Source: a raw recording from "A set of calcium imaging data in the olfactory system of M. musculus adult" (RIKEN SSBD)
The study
In vivo two-photon GCaMP imaging of the adult mouse olfactory system, from sensory neurons to mitral/tufted cells, comparing activity during nasal airflow and during odors at several dilutions.

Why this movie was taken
It is one of many odor recordings, not chosen for what it shows. The mouse is living and tracheotomized, with artificial sniffing (inferred, one cycle per 0.6 s). GCaMP3 reports calcium in mitral/tufted cells of the olfactory bulb (dendrites in glomeruli, inferred). Odor: propionaldehyde 1:1000 (dilution from the file name); onset about 55 s is inferred, not recorded, and no offset is given. Both panels show the same 509 x 509 µm field. Left: fluorescence. Right: dF/F against the mean of 48-53 s; black no change, red/yellow/white increase, blue/cyan decrease. Frames are 0.429 s apart (3-frame running mean), 39.9-77.3 s of an 81 s recording. No motion or bleaching correction; single sniffs are not resolved, and flicker or banding may be aliasing.

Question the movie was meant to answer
Does the calcium signal change around the inferred odor time, and if so where, in which direction and for how long?

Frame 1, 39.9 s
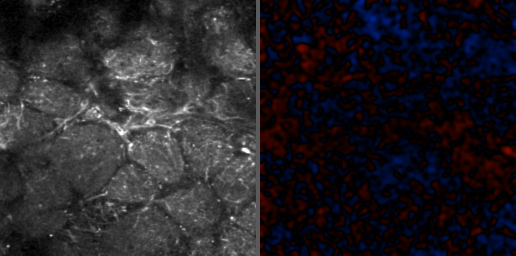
The mouse's olfactory bulb is at rest here, receiving air but, by the inferred timing, no odor yet. The rounded territories, roughly 80-140 µm across, are probably glomeruli, packed with the GCaMP3-bearing dendritic tufts of mitral and tufted cells. Brighter fibres running between them are probably dendrites of the same cells, and the dark seams likely hold unlabelled periglomerular cells, glia and vessels.

From other work, each glomerulus collects axons from sensory neurons expressing one odorant receptor. Those axons release glutamate onto the tufts, depolarization opens calcium channels and NMDA receptors, and calcium-bound GCaMP3 brightens. Local interneurons can inhibit the tufts, so odor may raise calcium in some glomeruli and lower it in others. Airflow alone can also drive sensory neurons mechanically, so rest need not mean silence.

Propionaldehyde, a small aldehyde, will test which glomeruli its receptors recruit. For now, calcium departs only weakly from the later 48-53 s reference: some glomerulus-sized patches sit slightly above it and others slightly below, amid fine-grained noise. This could be slow spontaneous or airflow-driven activity, though drift or bleaching could produce similar offsets. No glomerulus stands out as strongly active, and resting brightness itself mostly reflects indicator expression and dendrite density.

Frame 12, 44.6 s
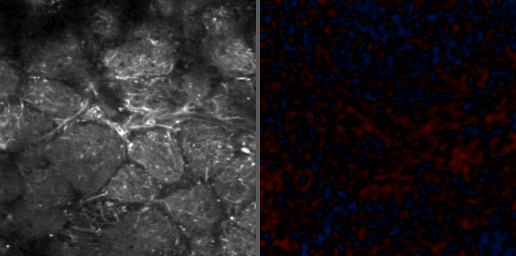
Before the inferred odor time, individual glomeruli are already showing brief, weak rises in calcium, one after another. The small glomerulus below the central one brightens at about 41.6 s and is fading by 42.5 s. Its lower neighbour then starts to rise at 42.9 s, is clearer at 43.8 s, and is back near baseline by 44.6 s. Each rise, about 8% at its crest, roughly fills one glomerulus and stops near its border, so the tufts of its mitral and tufted cells are probably depolarizing together. A glomerulus at the lower corner does the opposite, sinking about 6% below reference by 43.3 s, so background drive falls as well as rises.

In other work, gap junctions, shared glutamate and bursting external tufted cells synchronize cells of one glomerulus. Airflow-driven sensory input could be the trigger, but undersampled sniffing could also shape the timing, and frame averaging stretches short events.

The earlier offsets have largely dissolved or reversed within seconds, which argues against bleaching as their main cause. A small bright body, perhaps a soma, stayed mostly elevated until 43.8 s, then dropped.

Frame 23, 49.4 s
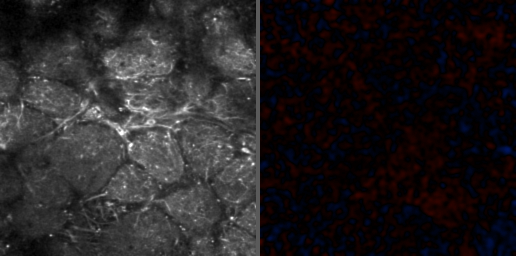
Glomeruli are still taking turns with brief, weak calcium rises before the inferred odor time. The clearest is in the bright glomerulus near the upper corner of the field, far from the central one: its tufts rise at 45.1 s, stay mostly elevated through 46.3-46.8 s, and are back near baseline by 47.6 s, with only a faint return along its upper edge at 49.4 s. The central glomerulus and the small one below it rise together at 45.1 s and again, more weakly, at 48.1 s. The lower neighbour, slightly raised at 46.3-46.8 s, rises again at 49.4 s. The recurrence, about every three seconds, suits rhythmic airflow input or intrinsic bursting of external tufted cells, but beating between sniffing and frame rate remains possible. The lower-corner glomerulus stays below reference until about 46.3 s, then recovers.

The small bright body, perhaps a soma, falls below reference by 47.6 s and is partly recovered at 49.4 s. The field shifts by less than half a micrometre, so its calcium probably did dip.

From 48 s these frames help define the reference, so the quieter map need not mean calmer cells.

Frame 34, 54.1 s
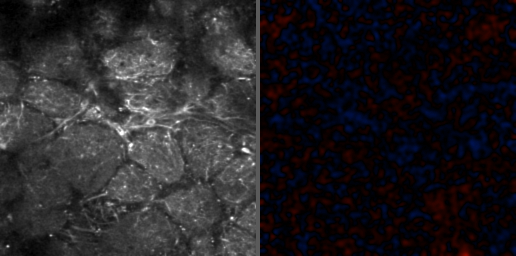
The olfactory bulb is still fluctuating weakly before the inferred odor time, with brief falls in calcium as well as rises. The central glomerulus dips at 50.2 s, the small one below it at 51.1 s, and the neighbour on the central glomerulus's other side more clearly at 53.2 s, mostly recovering by 54.1 s. Each dip roughly fills one glomerulus, so its tufts probably share a drop in drive or periglomerular inhibition. The first two may simply be troughs after small rises that lifted the 48-53 s reference; sniff aliasing also remains possible.

The lower-corner glomerulus moves the other way, cresting about 5% above reference at 51.5 s while the small one is low, and the lower neighbour rises again at 53.2 s while the adjacent glomerulus dips, so a uniform brightness change cannot explain these swings. The lower neighbour stays slightly raised at 54.1 s, when the tissue at the upper edge of the upper-corner glomerulus is also faintly up. All were active earlier, so this looks like continuing background rather than odor recruitment. The small bright body is elevated at 50.2-51.1 s, then returns near reference.

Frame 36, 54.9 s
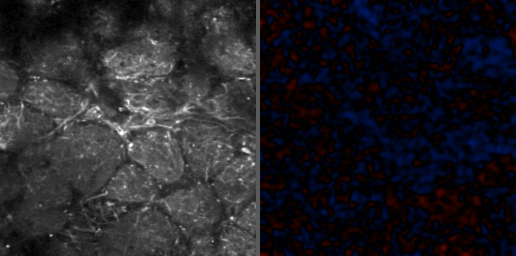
Just before the inferred odor time, calcium sinks slightly in several neighbouring glomeruli at once. The central glomerulus drops below reference at 54.5 s. By 54.9 s the weak decrease spans it and much of the neighbour that dipped at 53.2 s, so that neighbour's recovery was brief. A bright glomerulus near the upper corner, just below the one faintly raised at 54.1 s, also falls at 54.9 s.

Meanwhile the lower neighbour, weaker at 54.5 s, is raised again at 54.9 s. Opposite signs in adjoining glomeruli argue against a uniform brightness loss.

Tufts in the falling group probably share a trough in airflow-driven input, or inhibition spreading through periglomerular and short-axon cells; sniff aliasing could also produce such grouping. Odor-evoked suppression is possible, since the onset is uncertain and frame averaging blurs it, but these changes are no larger than earlier background, and no glomerulus shows clear recruitment.

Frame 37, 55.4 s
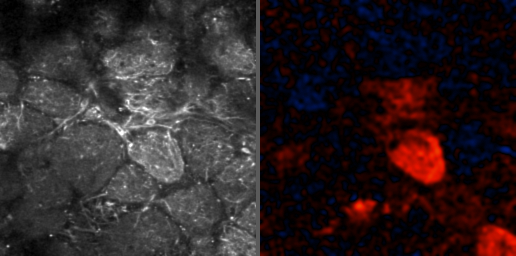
The olfactory bulb now shows its first clear recruitment, at about the inferred odor time: within one frame step, calcium rises strongly in a few glomeruli. The central glomerulus goes from slightly below reference at 54.9 s to a strong increase that fills it and stops at its border, visible even in raw fluorescence. A glomerulus partly cut off at the lower corner rises similarly, the fibrous one above the central glomerulus more weakly, and a small patch in the dendritic tangle below only locally.

Propionaldehyde-sensitive sensory axons are probably releasing glutamate onto these tufts, since the rises far exceed the earlier airflow-period fluctuations. Frame averaging blurs the exact start.

Most other glomeruli change little. A rounded glomerulus in the far upper field drops in the same step, about 4% below reference and slightly lower than its earlier dips, so a decrease may begin together with the increases. The large bright one in the upper field and the neighbour beside the central one sit slightly below reference, possibly through lateral inhibition, but no lower than earlier dips. The central glomerulus's dip at 54.5-54.9 s now looks like background rather than odor suppression.

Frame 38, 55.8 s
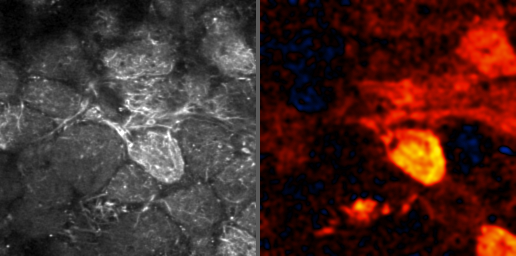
Odor recruitment is widening and strengthening. Calcium climbs further in the central glomerulus, the one at the lower corner and the small patch in the dendritic tangle. The bright glomerulus near the upper corner, which had dipped at 54.9 s, now joins them across its whole area. Its receptors may be less sensitive to propionaldehyde, or its input may arrive later in the sniff. Frame averaging limits the timing, but scan order alone is a poor explanation: the area beside the fibrous glomerulus is equally late although the fibrous one, at the same level of the field, was already active.

Calcium also rises in the fibrous glomerulus, the area beside it and the arched fibres above the central glomerulus's neighbour. These fibres are probably dendrites of recruited mitral or tufted cells, with calcium entering during action potentials; out-of-focus fluorescence may add to the weaker, diffuse part.

That neighbour's core and the far upper glomerulus stay slightly below reference, so the response remains selective, with local inhibition possible. The large bright upper glomerulus is now slightly above reference, so its earlier dip was probably background rather than sustained suppression.

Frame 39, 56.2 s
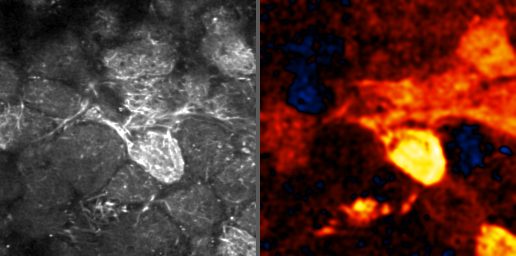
Propionaldehyde-driven activity is still building within the recruited set. Calcium climbs further in the central glomerulus, the lower-corner one, the upper-corner latecomer and the small patch in the dendritic tangle. Mitral and tufted cells are probably receiving repeated sensory input over successive sniffs, with calcium and slow GCaMP3 signals summing, although the three-frame average would also turn an abrupt rise into a ramp like this.

The fibrous glomerulus, the area beside it and the arched fibres strengthen too, as do the fibres entering the central glomerulus at its upper edge. That continuity fits dendrites carrying activity out of recruited tufts.

In contrast, the core of the central glomerulus's neighbour stays low and the far upper glomerulus falls slightly further, so its decrease becomes more continuous. Lateral inhibition from the rising neighbours could do this, but the timing cannot separate it from lost excitatory input: in other work, suppressed mitral/tufted calcium responses were nearly always accompanied by a fall in the glutamate reaching the same glomerulus (PMC8059884).

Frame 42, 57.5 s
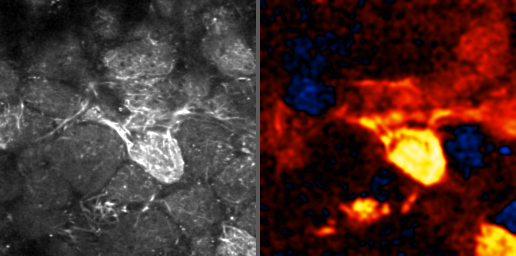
The odor response now splits into sustained and transient parts. The central glomerulus peaks at about 56.7 s and has lost only about a tenth of its rise by 57.5 s, while the lower-corner glomerulus and the small tangle patch hold. The upper-corner latecomer also peaks at 56.7 s, but loses two-thirds of its calcium signal by 57.5 s, and the area beside the fibrous glomerulus more than half. Odor removal alone would not easily explain this split; weaker receptor drive, adaptation or presynaptic inhibition of the sensory axons could. GCaMP3's own decay probably limits how fast the fall appears.

As the diffuse signal fades, a curved fibre joining the central glomerulus's upper edge to the arched fibres remains strongly active, so part of that arch probably belongs to the central glomerulus's own cells.

The neighbour's core stays suppressed. The far upper decrease concentrates in the one rounded glomerulus, with only a faint decrease in the territory above it. Tissue beside the lower-corner glomerulus, weakly raised at first, swings below reference from 56.7 s, so suppression there is outlasting the transient excitation.

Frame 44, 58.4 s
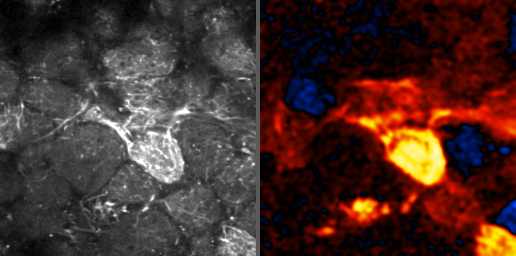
The transient part of the odor response is nearly over, while the sustained part holds. The upper-corner glomerulus loses most of its remaining calcium signal, fading evenly until its outline merges with faint background at 58.4 s, and the diffuse area beside the fibrous glomerulus fades with it. Drive to those tufts has probably almost stopped, leaving calcium clearance and GCaMP3's decay. The central and lower-corner glomeruli slip only slightly and the tangle patch not at all, so they are probably still receiving sensory input. The arched fibres also persist and stand out more as the surrounding signal fades, supporting their link to still-active cells.

The glomerulus between the central and lower-corner ones, the lower neighbour of the earlier period, rises step by step and fills much of its territory by 58.4 s. At about 15% it is already nearly twice its largest pre-odor rise, so it is probably being recruited about three seconds after the others, through slowly building drive or release from inhibition.

Suppression persists in the neighbour's core, the far upper glomerulus and beside the lower-corner one, so it is not simply tracking the fading excitation.

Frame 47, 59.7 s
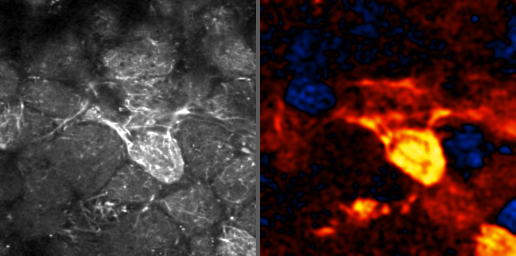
The odor response is now easing in its excited parts while suppression becomes more extensive. Calcium slips by about a fifth in the central glomerulus and the tangle patch, and by less in the lower-corner glomerulus and the arched fibres, yet all stay well above reference. Sensory input to these tufts has therefore probably not stopped, though receptor adaptation or presynaptic inhibition of the axons could trim the signal. Bleaching is an unlikely cause, since unresponsive glomeruli are not dimming. The upper-corner glomerulus is back near baseline.

The far upper decrease now fills a sharply bounded territory that matches a single rounded glomerulus, with weaker, patchy decreases in the territory above it. Sustained periglomerular inhibition fits, as does loss of airflow-driven input. The central glomerulus's neighbour stays suppressed with little change.

The rise between the central and lower-corner glomeruli reaches about 18% by 58.8 s and, after a slight dip, is at that level again at 59.7 s. Its recruitment is therefore pausing rather than ending, even as the early responders lose drive.

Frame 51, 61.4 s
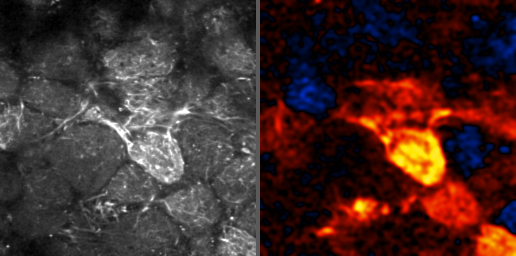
The glomerulus between the central and lower-corner ones is now clearly recruited, about six seconds after the inferred odor onset, on top of the weak rise already present at 58.4 s. From 60.1 s its calcium climbs at each step, and by 61.4 s it reaches about 29% and fills a sharply bounded territory that is also brighter in raw fluorescence. Its mitral and tufted cells are probably depolarizing together, through slowly building receptor drive, release from inhibition or external tufted bursting. Slow, facilitating rises in glutamate onto mitral/tufted dendrites are known from other work (PMC8059884). Spillover from the central glomerulus is unlikely, since that glomerulus eases slightly and then holds.

The upper-corner glomerulus moves the other way: a patchy decrease spreads into it from 61.0 s, so its brief excitation is giving way to weak suppression. Inhibition outlasting the excitatory input, or reduced airflow-driven input, could explain this.

The central glomerulus's neighbour stays suppressed, and the far upper decrease deepens slightly.

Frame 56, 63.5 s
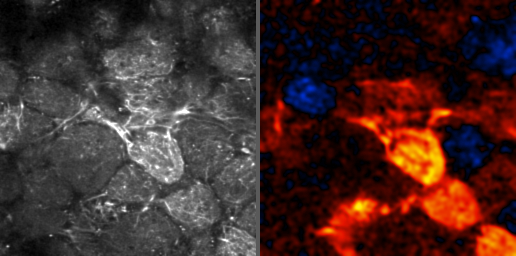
Late recruitment is still building about eight seconds after the inferred odor onset, as the earliest responders ease. In the glomerulus between the central and lower-corner ones, calcium climbs almost every step to about 40% and approaches the lower-corner level by 63.5 s, so its tufts are probably receiving growing net excitation. Short fibre segments at its tangle-facing edge strengthen too and may be its own dendrites.

A second late rise, already emerging beside the tangle patch at 60.5-61.4 s, strengthens and spreads into a curved band by 63.5 s. It could be part of another glomerulus or dendrites of late-recruited cells. The small glomerulus below the central one also drifts upward, beyond its pre-odor range, at about 13% by 63.1 s. The central glomerulus and arched fibres meanwhile fade, perhaps through adaptation, so a general increase in drive is unlikely.

Suppression now fills much of the upper-corner glomerulus and deepens slightly in the far upper one, while the decrease beside the lower-corner one shrinks.

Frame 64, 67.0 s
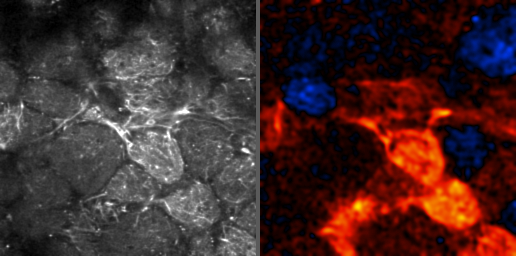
The odor response is now passing from early to late responders, about twelve seconds after the inferred onset. Calcium falls gradually in the central and lower-corner glomeruli, to about a third of their peaks in the central one and under half in the other, while the late-recruited one between them rises to a plateau near 65 s, matches the central glomerulus around 65.3-65.7 s and exceeds it by 67.0 s. Bleaching or a uniform loss of odor cannot explain such diverging trends. The early tufts are probably losing net drive through receptor adaptation or presynaptic inhibition, while input or intraglomerular excitation is maintained in the late one.

The curved band beside the tangle patch also strengthens, and the fibres bridging toward the late glomerulus brighten, so some may be its cells' dendrites. The small glomerulus below the central one climbs slowly too, to about 15%. The fibre end above the central glomerulus barely fades as that tuft declines, so it may reflect only some of its cells, or another glomerulus's.

Suppression becomes fuller and more sharply bounded in the upper-corner glomerulus, and persists in the far upper one and the central one's neighbour. Inhibition or lost airflow drive thus outlasts the early excitatory peak.

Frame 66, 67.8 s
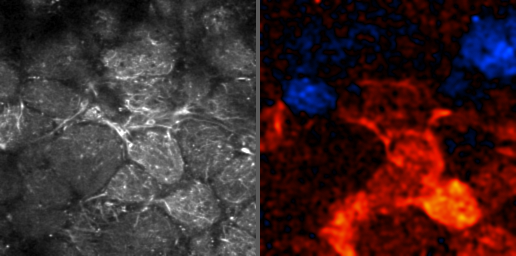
Propionaldehyde drive to the early responders now appears to be collapsing, about 12-13 seconds after the inferred onset. The central glomerulus, lower-corner glomerulus and tangle patch lose a little calcium signal by 67.4 s, then much more by 67.8 s, far faster than their earlier easing. Odor removal is the likeliest cause, although no offset is recorded. The fibres joining the central glomerulus fade too, including the fibre end that had barely faded before, which weakens the case that it belongs to another glomerulus.

At the same time, the central glomerulus's neighbour returns to baseline, ending more than ten seconds of suppression, and the tissue beside the lower-corner one edges above reference, consistent with release from odor-driven suppression. The small bright body next to that neighbour rises with it. The small glomerulus below the central one reaches about 18%, but it had been climbing for several seconds, so release at offset cannot be its main cause.

The late-recruited glomerulus stays strongly active, so lingering receptor activation or intraglomerular excitation may sustain it. Suppression instead deepens in the upper-corner glomerulus and appears just below it, and persists in the far upper one, so inhibition is not lifting everywhere at once.

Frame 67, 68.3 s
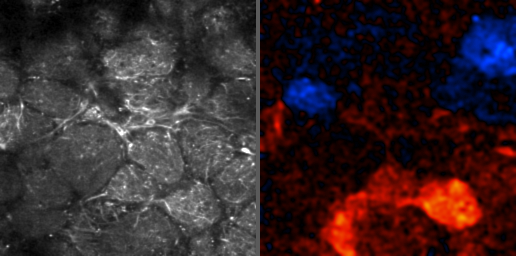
Calcium in the central glomerulus has now collapsed to baseline, completing in roughly a second a fall that follows more than ten seconds of slow easing. The fibres joining it and the arched fibres fade with it, leaving only short remnants, and the lower-corner glomerulus drops to a weak signal. This shared, abrupt loss fits drive from the sensory axons stopping, with residual calcium clearance and GCaMP3 decay setting the tail. Frame averaging prevents finer timing.

The late-recruited glomerulus and curved band barely change, so their excitation outlasts that of the early responders. Receptors that release the odor slowly, or persistent external tufted bursting, could explain this. The small glomerulus below the central one also stays weakly raised, so its signal is not simply spillover from the central tuft.

The central glomerulus's neighbour passes through baseline and is now slightly raised, about 6% above reference, as is the small bright body beside it, so its suppression may be reversing rather than just ending. The upper-corner glomerulus does the opposite, reaching its deepest decrease, about 20%, and weak suppression spreads through the territories just below it. Since excitation nearby is falling, this may be offset inhibition or loss of remaining excitatory input.

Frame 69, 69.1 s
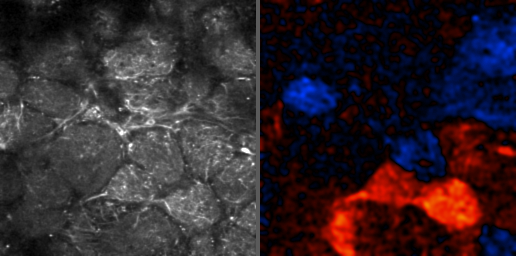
The two strongest early responders now undershoot their pre-odor baseline, while a neighbour that was suppressed during the odor swings into excitation. Calcium in the central glomerulus drops below reference by 68.7 s and stays there at 69.1 s, within sharp borders, and the lower-corner glomerulus follows. Such an abrupt, paired reversal argues against bleaching. After strong odor drive, adapted receptors or depressed axon terminals may pass less airflow-driven input, while lingering inhibition or calcium-activated potassium currents may quiet the tufts.

The central glomerulus's neighbour, about 6% below reference until 67.0 s, is now about 12% above it, with active fibres filling it. The small bright body at its far side and a short process reaching from it rise with it. Postinhibitory rebound, release from lateral inhibition by the silenced responders, or recovery of receptors that propionaldehyde had inhibited could all cause this. Tissue beside the lower-corner glomerulus, also suppressed earlier, rises weakly too. The small glomerulus below the central one holds near its highest level.

The late-recruited glomerulus eases only slightly, and the curved band loses a little. Suppression lightens in the upper-corner glomerulus while spreading just below it, and persists in the far upper one without rebound.

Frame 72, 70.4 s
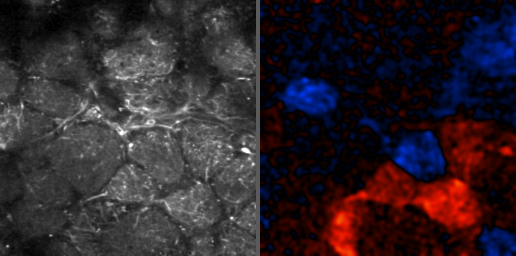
The undershoot in the central glomerulus is now filling in as the late responders begin to wane. Its decrease was patchy at 69.1 s, with a spared spot inside, but covers the whole sharply bordered territory by 70.0-70.4 s, so nearly all its tufts are probably below their resting drive. The fibres joining its upper edge also fall below reference, including a strand on the side away from the neighbour. These fibres were active with the tuft, so their shared reversal strengthens the case that they are dendrites of the same cells.

The late-recruited glomerulus loses calcium at each step, and the small glomerulus and curved band fade more modestly. This decline is much slower than the central collapse, suggesting that receptor drive or recurrent excitation runs down rather than stops. The neighbour that was suppressed during the odor behaves differently: its rebound holds at about 12-13%, and the small bright body beside it stays raised. Rebound there and afterdischarge in the late responders therefore probably have different sources.

Suppression just below the upper-corner glomerulus thins but remains, while the far upper decrease persists unchanged.

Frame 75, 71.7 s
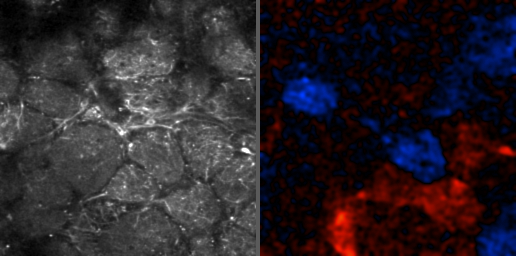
The late excitation keeps running down, while the undershoot of the early responders outlasts it. Calcium falls by half or more in the late-recruited and small glomeruli by 71.7 s, and by about a third in the rebounding neighbour of the central one. Their afterdischarge is probably ending as residual receptor drive, recurrent excitation or rebound fades, with GCaMP3 decay smoothing the tail. The curved band dims much less and is now among the strongest signals, so it may belong to cells other than the late tuft's. The small bright body beside the neighbour does not fade at all, so its cell is still being driven or is firing on its own.

The central glomerulus stays clearly below reference, and its strand stays low too. An undershoot lasting about three seconds suits adapted receptors or depressed axon terminals better than a brief burst of inhibition. The lower-corner decrease persists as well.

Suppression also persists in the far upper and upper-corner glomeruli, with a diffuse decrease below the latter.

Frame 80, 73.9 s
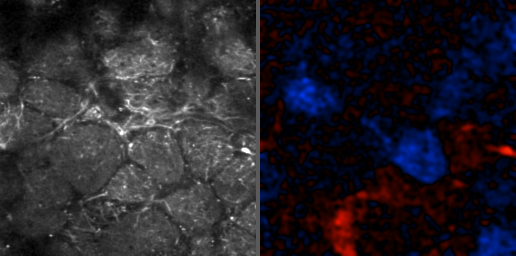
The late afterdischarge has nearly burned out, while the early responders remain below rest. Calcium in the late-recruited glomerulus falls steadily until about 73.0 s, leaving only scattered weak signal and a small spot at its edge nearest the central glomerulus. Its residual drive has probably ended. The small glomerulus below the central one is back within its pre-odor range. The curved band loses about a third of its signal but remains active, so it is running down more slowly than the late tuft and may belong to other cells.

The central undershoot shows no recovery. At about six seconds after the collapse, adapted receptors or depressed terminals still fit best; in other work, habituation of glomerular responses after a longer, 30-s odor came from reduced peripheral input while axon-driven responses were spared (PMC4585128), which would favour the receptors. The lower-corner decrease persists, but suppression in the upper-corner glomerulus thins by 73.9 s.

The neighbour's rebound fades to about 5%, while the small bright body stays about 30% above reference and its process still shows raised calcium along a line toward that neighbour. This supports a soma with its dendrite, perhaps a tufted or juxtaglomerular cell of that glomerulus; the field shifts too little for movement to explain it.

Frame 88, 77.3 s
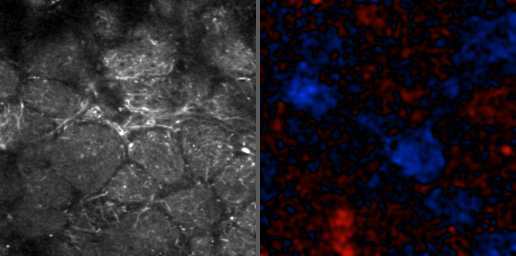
The late-recruited glomerulus now appears to undershoot too. Its last weak calcium signal is gone by 74.3 s, and a faint decrease emerges around 74.7-75.6 s and persists to 77.3 s. At about 4% it is far shallower than the central undershoot, but slightly deeper and longer than this glomerulus's own pre-odor dips. A dip that follows its own later excitation suits a use-dependent loss of drive in each glomerulus, such as adapted receptors or depressed terminals, better than one shared wave of inhibition.

Meanwhile the lower-corner glomerulus recovers substantially, and the central one hardly at all, with its strand still low. The far upper and upper-corner decreases persist, so suppression outlasts the odor response there. Unresponsive glomeruli are at baseline, which makes a general bleaching or drift an unlikely cause.

Background activity seems to be resuming: the neighbour of the central glomerulus, its rebound over, rises weakly until 76.9 s and fades by 77.3 s, as the territory just above it rises. The curved band barely dims and stays active. The small bright body declines but is still raised, and its process is only intermittently visible, so its link to a dendrite remains unproven.

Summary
In the olfactory bulb, each glomerulus receives sensory axons carrying one odorant receptor, and GCaMP3 reports calcium in the mitral and tufted cells they drive. Before about 55 s, glomeruli rose and dipped weakly and briefly, probably from airflow-driven or intrinsic activity. At 55.4 s the central and lower-corner glomeruli were strongly recruited, peaking near 56.7-57.1 s and then easing to a third to two-fifths of their peaks. The upper-corner glomerulus joined at 55.8 s, faded by 58.4 s and was suppressed from 61.0 s. Other glomeruli, including the far upper one and the central one's neighbour, fell below reference early in the response. From about 58 s a glomerulus between the two early responders rose slowly, reached a plateau near 65 s and overtook the central one by 67.0 s. At 67.4-68.3 s the early responders collapsed, probably because odor ended, then undershot baseline from 68.7 s. As they collapsed, the suppressed neighbour swung to excitation, cresting near 70 s. Late excitation in the tuft between the early responders ran down by about 74 s. At 77.3 s the central undershoot and some suppression persisted.

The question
Yes: calcium changes at about the inferred odor time, selectively and in both directions. Increases in the central and lower-corner glomeruli last about 12-13 s (55.4-67.8 s), the upper-corner increase about 3 s, and late excitation from about 58 s to 74 s, with a curved band still active at the end. Decreases are clear at 59.7 s; the central one's neighbour recovers by 67.8 s and then rebounds to about 12% above reference for several seconds, but the far upper decrease persists at 77.3 s. The movie clearly answers where and in which direction, best shown at 55.4, 59.7, 68.3 and 69.1 s against 39.9 s. It answers how long only partly: odor timing is inferred, and some decreases outlast the movie. Bleaching or lateral drift are unlikely causes, since unresponsive glomeruli end at baseline and the field shifts by less than half a micrometre. Two other recordings of the same field with the same odor show the same onset, slow recruitment, collapse and rebound within about a second, so the pattern is not a chance fluctuation; without an air-only control it still cannot be proved that propionaldehyde caused it.

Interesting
1. One glomerulus builds up slowly over about ten seconds and outlasts the early responders. Slow receptor activation, release from inhibition or recurrent external tufted excitation could explain it. The timing is clear and repeats in the two other recordings, the mechanism is uncertain. Imaging sensory axons and tufts together, with varied odor dilution and duration, would separate input from bulb circuitry.

2. Early responders undershoot baseline after their collapse, and the late one weakly follows. This could reflect use-dependent loss of airflow drive through adapted receptors or depressed terminals; in other work, habituation after a 30-s odor was peripheral (PMC4585128), which favours receptors. I am confident of the central undershoot, less of the late one and of the cause. Pausing airflow should weaken an undershoot caused by lost airflow drive; axon imaging would locate the loss.

3. Suppression has different time courses. The central one's neighbour reverses to excitation as the odor response collapses, together with a small bright body beside it; the far upper glomerulus neither recovers nor rebounds; and the upper-corner one switches from excitation to suppression, deepest at the collapse. The reversal repeats in both other recordings, but the far upper decrease is much weaker there and the upper-corner suppression starts earlier, so those two vary between trials. Lateral inhibition with rebound, receptor inhibition by the odor, or lost drive from external tufted cells could be responsible; other work found that suppressed tufts usually also receive less glutamate (PMC8059884). Repeated trials with local GABA-receptor blockade and axon imaging would help.

